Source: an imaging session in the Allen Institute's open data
# A motor cortex neuron that fires during drinking, and sometimes earns the next drink

For nine minutes, one neuron in a mouse's motor cortex controlled a water spout. When the neuron fired, the spout moved towards the mouth. One might expect such a cell to learn to fire on cue, a little better with each trial. This one showed no response to the cue and was nearly silent most of the time. Twice it came alive for a little over a minute, together with six other cells, and the mouse collected one reward after another. Then it stopped, and the second half of the session brought no water at all.

Part of the explanation lies in what the cell did before it had any control: it fired while the mouse drank. Connecting such a cell to the spout can make a loop. Water is followed by firing, the firing runs on into the next trial, and that brings more water. The loop probably accounts for most of the fast successes. It does not account for the slow ones, or for what started each run and kept it going.

## The circuit and the experiment

The cells lay 125 micrometres deep in primary motor cortex, at the top of layer 2/3, in a 100-day-old female mouse. She carried the red calcium indicator jRGECO1a, which in these Thy1 lines is found mainly in excitatory pyramidal neurons (Dana and colleagues, PLoS One, 2018). Noradrenaline axons had also been targeted with a green indicator, and the colour that was read out is not recorded. The 40 hand-picked signals described here behave like separate cortical cells, and I treat them as such. Activity is given as percent brightening above rest, measured about 19 times a second.

The mouse sat head-fixed in a tube. Each trial began with the spout withdrawn and a sound cue. When the controlling neuron brightened by more than about 56%, the spout stepped closer, after a delay of 0.1 to 0.2 seconds. Nine steps within ten seconds brought it into position, and a lick then released water. There were 50 complete trials. Five minutes earlier, in a short warm-up, the spout had come in without any help from the neuron and the mouse had taken four rewards. How much training she had on earlier days is not recorded.

Work in rats shows that rewarding a single motor cortex neuron can change its firing, and that in some cell types the activity leading up to reward grows with practice (Scientific Reports, 2020, PMC7672061). All the measurements below come from this one session in one mouse.

## Success came in two bouts

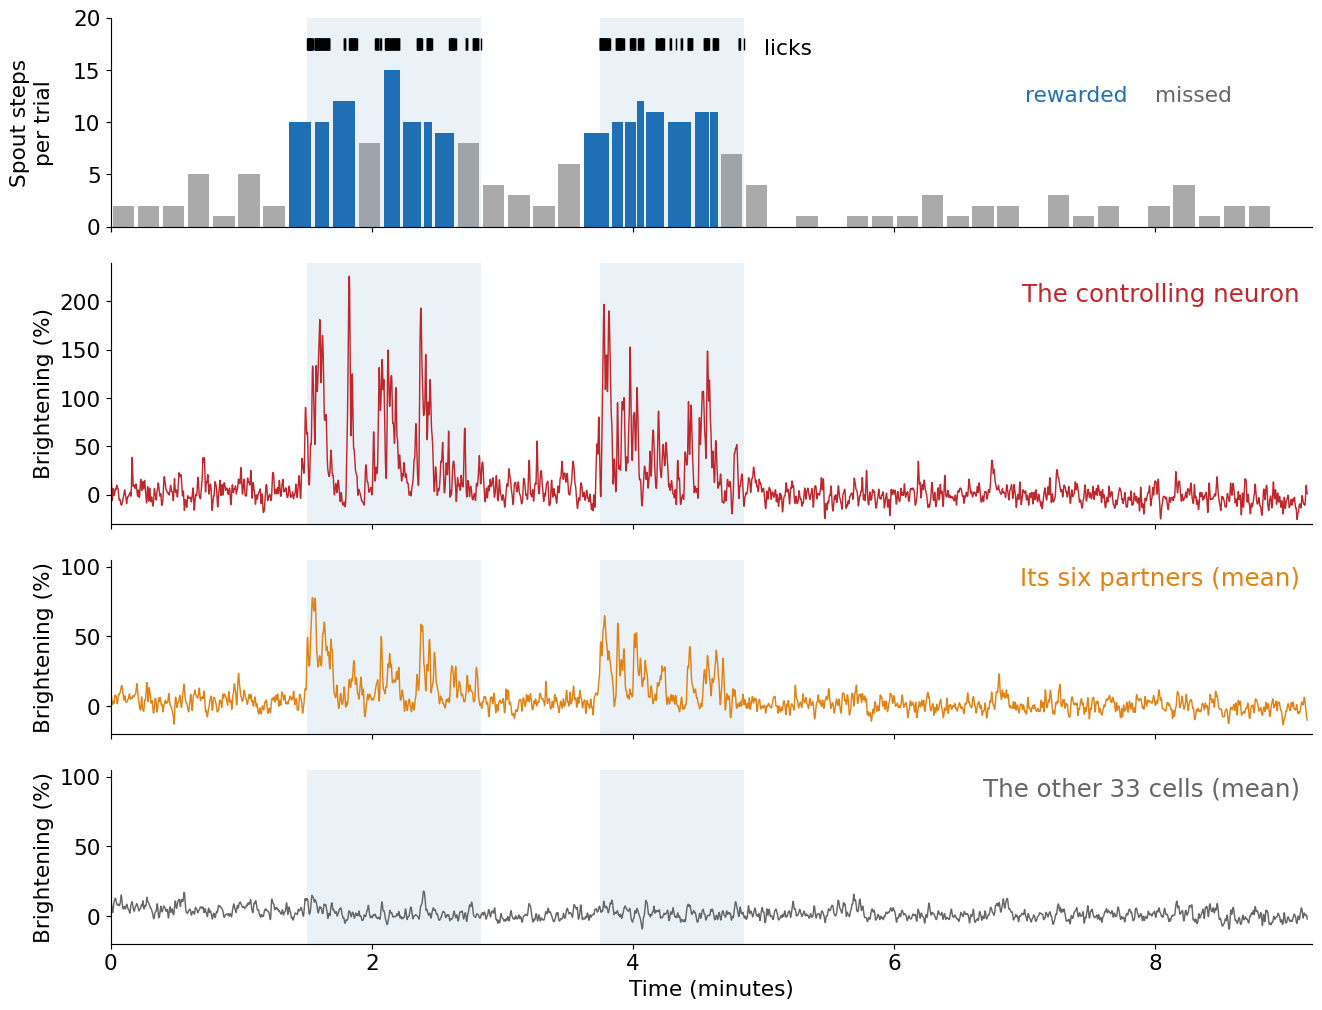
The mouse earned 15 rewards, all in two runs. She failed the first seven trials, won seven of the next eight, failed five, won eight in a row, and failed the last 22. A success was followed by another in 12 of 15 cases, a failure by a success in only 3 of 34. None of 100,000 random reorderings of the trials was so clumped.

Detected licking marks out the two bouts, shaded in the figure, which lasted 80 and 66 seconds. During them the controlling neuron produced 21 calcium events a minute, with a typical peak of 116%. In the quiet periods it produced 1.6 a minute, with a typical peak of 44%. Six other cells, which I call its partners, also averaged more than 10% brighter during the bouts. The mean brightness of the remaining 33 changed by only 0.2%.

The spout kept twitching even in the quiet periods, by two steps per trial on average. Much of this was measurement noise. Of the threshold crossings at those times, 95% lasted a single image, and only about a quarter of the steps followed a detectable calcium event. So for most of the session the mouse received feedback that said little about her neuron, which may have made the rule harder to discover.

The simplest reading is that the mouse moved between an engaged and an idle state, that a few cells followed the change, and that the task could be solved in only one of the two. No lasting improvement appeared.

## The controlling neuron fired during drinking before it controlled anything

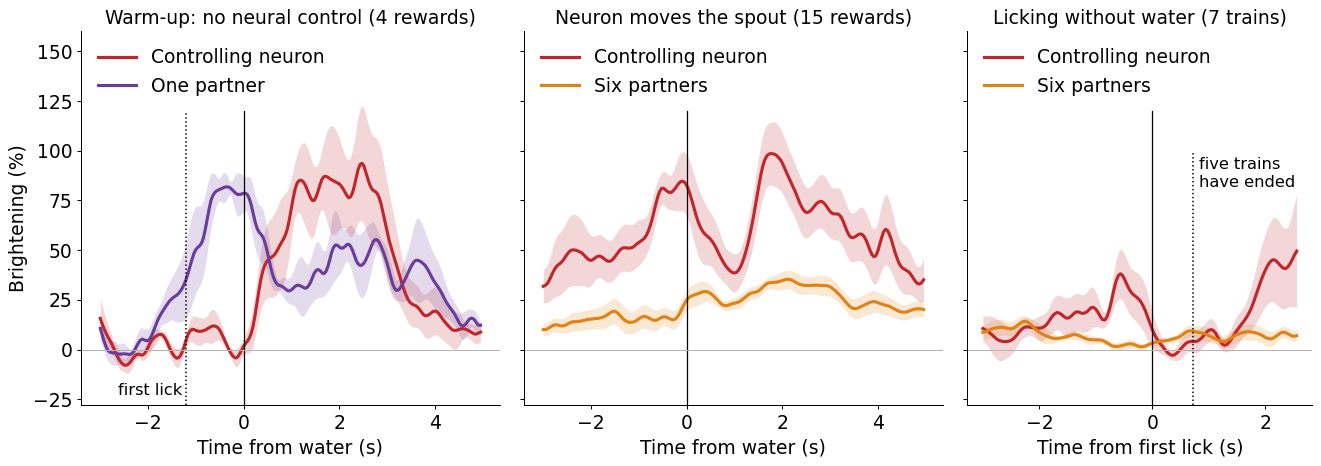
In the warm-up, shown on the left, the neuron stayed at 4% during the two seconds before water. It began to rise about 0.3 seconds after water, averaged 77% between one and three seconds, and responded to all four rewards. The approach of the spout was not enough. On one trial the spout arrived, the mouse did not lick, and the cell stayed at rest.

Nor did the cell simply follow the tongue. The mouse began licking about 1.2 seconds before each warm-up reward. During the first second of this licking the controlling neuron remained at 5 to 14%, while one of its partners brightened by 38 to 80%. On these four trials the two cells took different parts of the same act, one its beginning and the other its continuation. The division was not fixed, because in the task that partner was brighter in the second second of licking than in the first.

Once the neuron controlled the spout, its brightness after water was almost unchanged, at 79%. In all, two-thirds of its above-threshold signal fell between a reward and the next cue. These intervals made up a tenth of the session, although the apparatus lengthened them when the cell stayed active. Only 23% fell in the periods when the spout was waiting to be moved.

It would go too far to call it a water detector. Across seven trains of licks that brought no water, shown on the right, it stayed at 3% for the first second, but five of these trains were over within about 0.7 seconds. Of the two that lasted more than two seconds, one left the cell near rest, and in the other it rose above 100% with nothing to drink. Its largest event of the session also began without water, building up after a short dry train and earning a reward. The most responsive partner reached about 60% two seconds after water, yet it too sometimes exceeded that level with no water present. Drinking nearly always meant longer licking, so this session cannot separate the water from the movements.

Recordings elsewhere in frontal cortex have found that apparent reward responses are often tied to the movements of consumption (Horst and Laubach, Frontiers in Neuroscience, 2013). In a survey that included motor cortex, only 5% of neurons responded to reward independently of licking (Ottenheimer and colleagues, eLife, 2023). My guess is that the controlling neuron follows something that usually comes a second or so into drinking, such as a jaw movement, a swallow or a shift of the forelimbs, and that the mouse sometimes does the same thing without water.

## The neuron peaked twice around each reward

Under closed-loop control the neuron had two peaks around each reward, as the middle panel shows. It averaged 74% in the last second before water, sank to 42% about a second after it, and rebounded to 89% between 1.5 and 2.5 seconds. The rebound appeared after 13 of the 15 rewards.

Across 21 well-separated trains of licks, the controlling neuron fell from 55% in the second before the first lick to 35% in the second after it. It fell just as far after equally bright moments with no licking, so the dip is probably the ordinary end of a burst and needs no suppression by licking. Its partners did follow the licks, rising from 8% to 16% and increasing in 18 of the 21 trains. At the very start of the two bouts, the controlling neuron became active 2.3 and 1.3 seconds before the first detected lick. The partners, taken together, rose at about the time of that lick.

This lead should not be read as motor planning. The apparatus guarantees it, because the spout comes within reach only after the neuron has fired, and licks at a distant spout go undetected. In the warm-up the neuron did not lead licking at all. The rebound, however, is not imposed by the apparatus. It is probably the cell's old drinking response, surviving alongside its new job.

The cue itself did little. Over 32 cues in the quiet periods, none of the 40 cells responded reliably, and the controlling neuron changed by −3%, with an uncertainty of about 2%. The event that was supposed to start the neuron had no detectable hold on it.

## One reward's activity can pay for the next

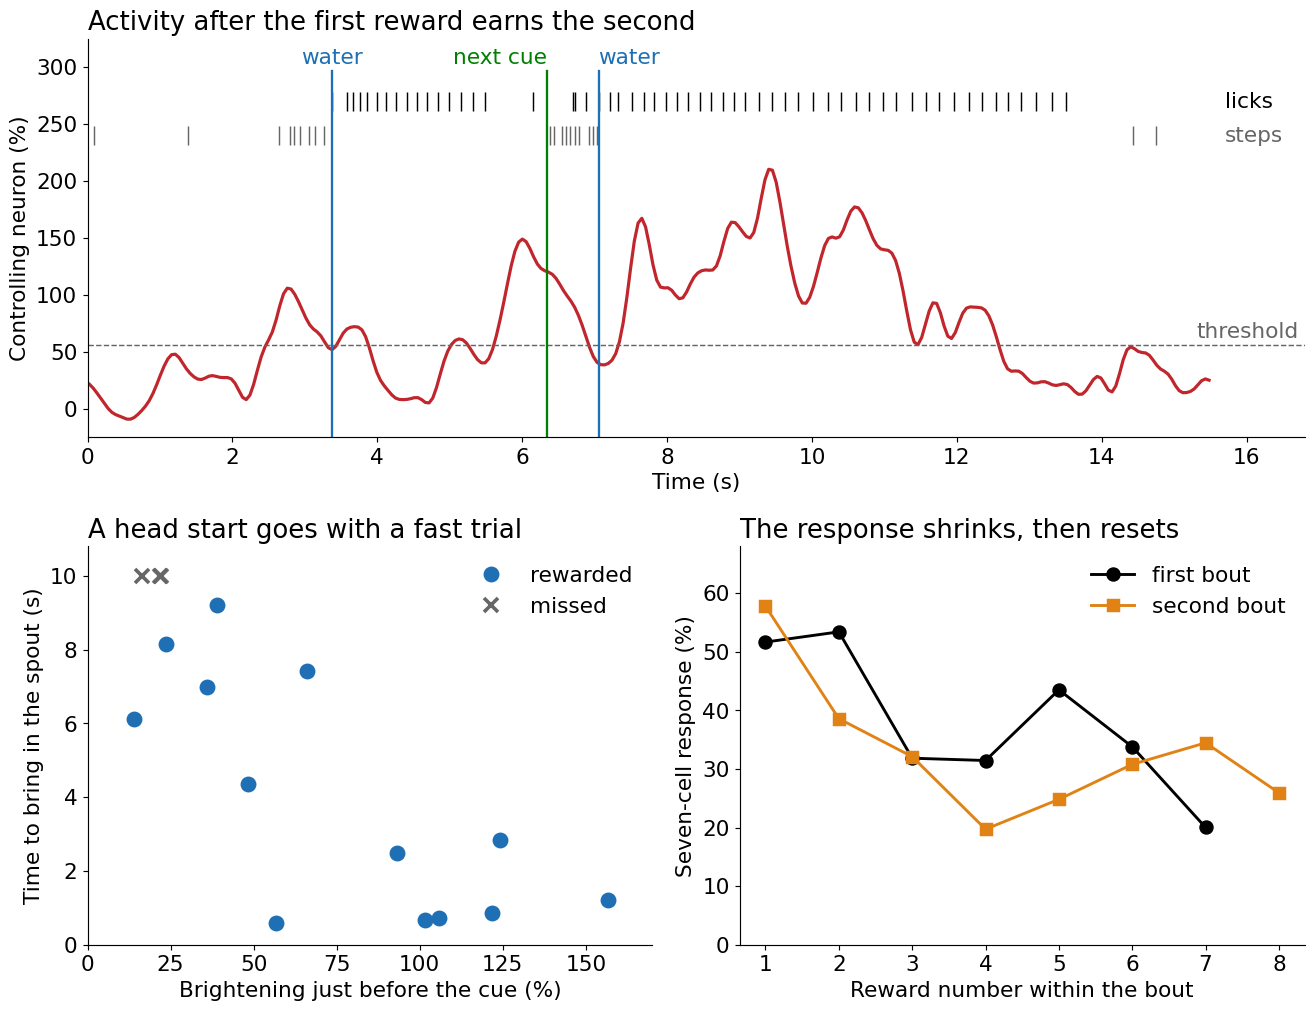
The next cue typically came three seconds after water. The apparatus required only a fifth of a second of low activity before moving on, and this check ended a second and a half before the cue, so the neuron could pass it and then rebound. The top panel shows the first two rewards of the session. The first took nine seconds to earn. The neuron then dipped, rebounded, and was still bright when the next cue came, so the spout covered the whole distance in 0.7 seconds.

Sixteen trials began inside a bout. In six, the neuron was already above 90% in the second before the cue, and all six were won within 2.9 seconds. Four of these took 0.7 to 1.2 seconds. In the other ten the neuron was below 70%, and nine of these took over four seconds or failed. The exception, won in 0.6 seconds, came while many images were being dropped. The rank correlation between this head start and the time taken was −0.73. Five of the six large head starts directly followed a reward, and the other followed dry licking.

The fastest trials therefore look like skill but need none. A late response from one trial simply spills into the next, helped by the slow decay of the calcium signal.

There are limits to this account. Eight of the 15 successes, including the first of each bout, took more than four seconds and needed fresh activity. Even without a large head start, the trial after a reward was won in 7 of 10 cases, against 3 of 34 after a failure, so something longer-lasting than the spill-over held the runs together. Activity before the cue also predicted speed in the partners and in the average of the other 33 cells, with a correlation of about −0.6 for each. A general state of engagement could thus produce both the head start and the success. Rewards were never withheld or delayed to test the loop directly.

## The response shrank within each bout, then reset

In the three seconds after the first reward of each bout, the seven cells brightened by an average of 52% and 58%. After the last reward of each bout they reached only 20% and 26%, with three of the cells supplying most of the fall. The lower right panel shows the decline, which had a rank correlation of −0.61 with reward number (p = 0.02 against shuffled order). After 69 seconds without water between the runs, the response was back in full. The four warm-up rewards showed a smaller fall, from 38% to 28%.

This recovery argues against bleaching or satiety as the reason the first bout ended. It fits adaptation, or a surge of arousal when water returns after a gap. My guess is that whatever faded here also ended both runs after seven or eight rewards.

That idea rests on two bouts, and the evidence is uneven. The trend is not reliable without the first rewards (p = 0.16), or in the controlling neuron alone (p = 0.11). The response was also larger when the mouse licked more, with a rank correlation of 0.54, so the cells may partly reflect how vigorously she drank.

## The group existed before the task

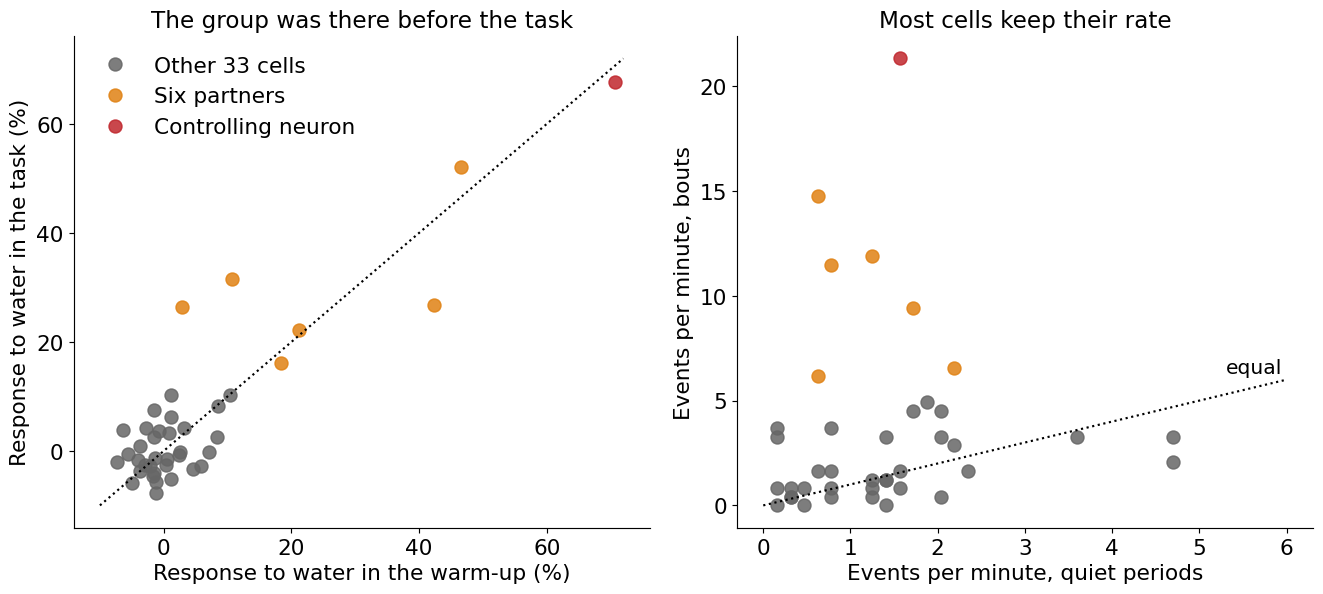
The partners were identified by their activity in the bouts, so the warm-up provides a separate check. Six of the seven cells that responded most to warm-up water were members of the group. Across all 40 cells, responses to water in the warm-up and in the task correlated at 0.89, or 0.81 without the controlling neuron. The task mostly drew on a pattern that was already there.

One partner was a clear exception. It barely responded to warm-up water, at 3%, but reached 26% in the task. It was active before task rewards as well, and it was the only member with no reliable link to licking. It may follow whatever the mouse did to move the spout, although four warm-up rewards are too few to show that it had changed.

Within the bouts, pairs of group members correlated at 0.29 on average, where time-shifted traces stayed below 0.09. The partners' activity predicted the controlling neuron with a correlation of about 0.5, using a relation fitted in the other bout. In the quiet periods their mutual correlation fell to 0.07, no more than the 0.09 among the other cells. They stand out as a group only while the behaviour is under way. This fits shared input that arrives with drinking, though connections between them could be hidden at rest, when about half of each signal's variation is noise.

Licking also touched cells outside the group. Within the bouts, 11 of the 40 cells were reliably brighter during licking and six were dimmer. Outside the group these changes were small, 3 to 10%. The dimming might reflect local inhibition, but effects of this size could also come from tissue movement.

## The rest of the circuit stayed sparse

The 40 cells produced 727 calcium events, counted as peaks well clear of the noise. Only 20 downward deflections met the same standard. The median cell had 1.5 events a minute, and the eight busiest supplied 44% of the total. A typical event peaked at 64% and lasted about 0.6 seconds at half height. Events smaller than roughly 40% were missed, so these are probably bursts of spikes.

At any moment, about 3% of the cells were clearly active in the quiet periods and 7% in the bouts. The seven group members went from 1.3 to 11.7 events a minute. The other 33 went from 1.4 to 1.8, which is not a reliable change. At rest, therefore, the group looked like any other set of cells. Because their events crowded into the bouts, the intervals between them were about twice as variable as random timing would give, whereas the other cells' intervals were about as variable as random.

The two busiest cells of the quiet periods, at 4.7 events a minute each, did not change reliably in the bouts. At rest they rose and fell together with a correlation of 0.46, the highest of any pair, so the quiet periods had some organised activity of their own. The bouts seem to select particular cells, as a specific input would, more than they raise the excitability of all of them.

## What else could explain it

Brain movement does not account for the bouts. The image was typically displaced by 0.9 micrometres during them and 1.0 outside them. The controlling neuron stayed at rest during quiet-period shifts of more than 2 micrometres, and averaged 39% in the bouts when the shift was under 1 micrometre. Movement was sampled only once a second, so fast jolts from licking could have been missed.

A shared glow from surrounding tissue would have lifted the other cells too, and it did not. No two signals shared their noise as copies of one cell would. The final silence was not a loss of the image either, because 30 of the other 33 cells went on producing events. The controlling neuron's resting brightness did fall by about 5%. That could have cost a few chance steps, but it could not have hidden events that doubled its brightness.

Arousal and body movement remain open. There was no running wheel, and no pupil or limb measurements were available. Noradrenaline and acetylcholine axons in cortex are known to track arousal and bouts of movement (eLife, 2023, PMC10238096), so they are candidates for what opened and closed the two bouts. That is a guess.

Finally, the cells were picked by hand, and the controlling neuron may have been chosen precisely because it responded so strongly in the warm-up. Seven in 40 is therefore no estimate for motor cortex as a whole. What the session does suggest is that a neuron's existing role can shape how it performs in a brain–computer interface. Here a cell that fired during drinking carried a head start into five of its 15 successes, without any sign of lasting control.

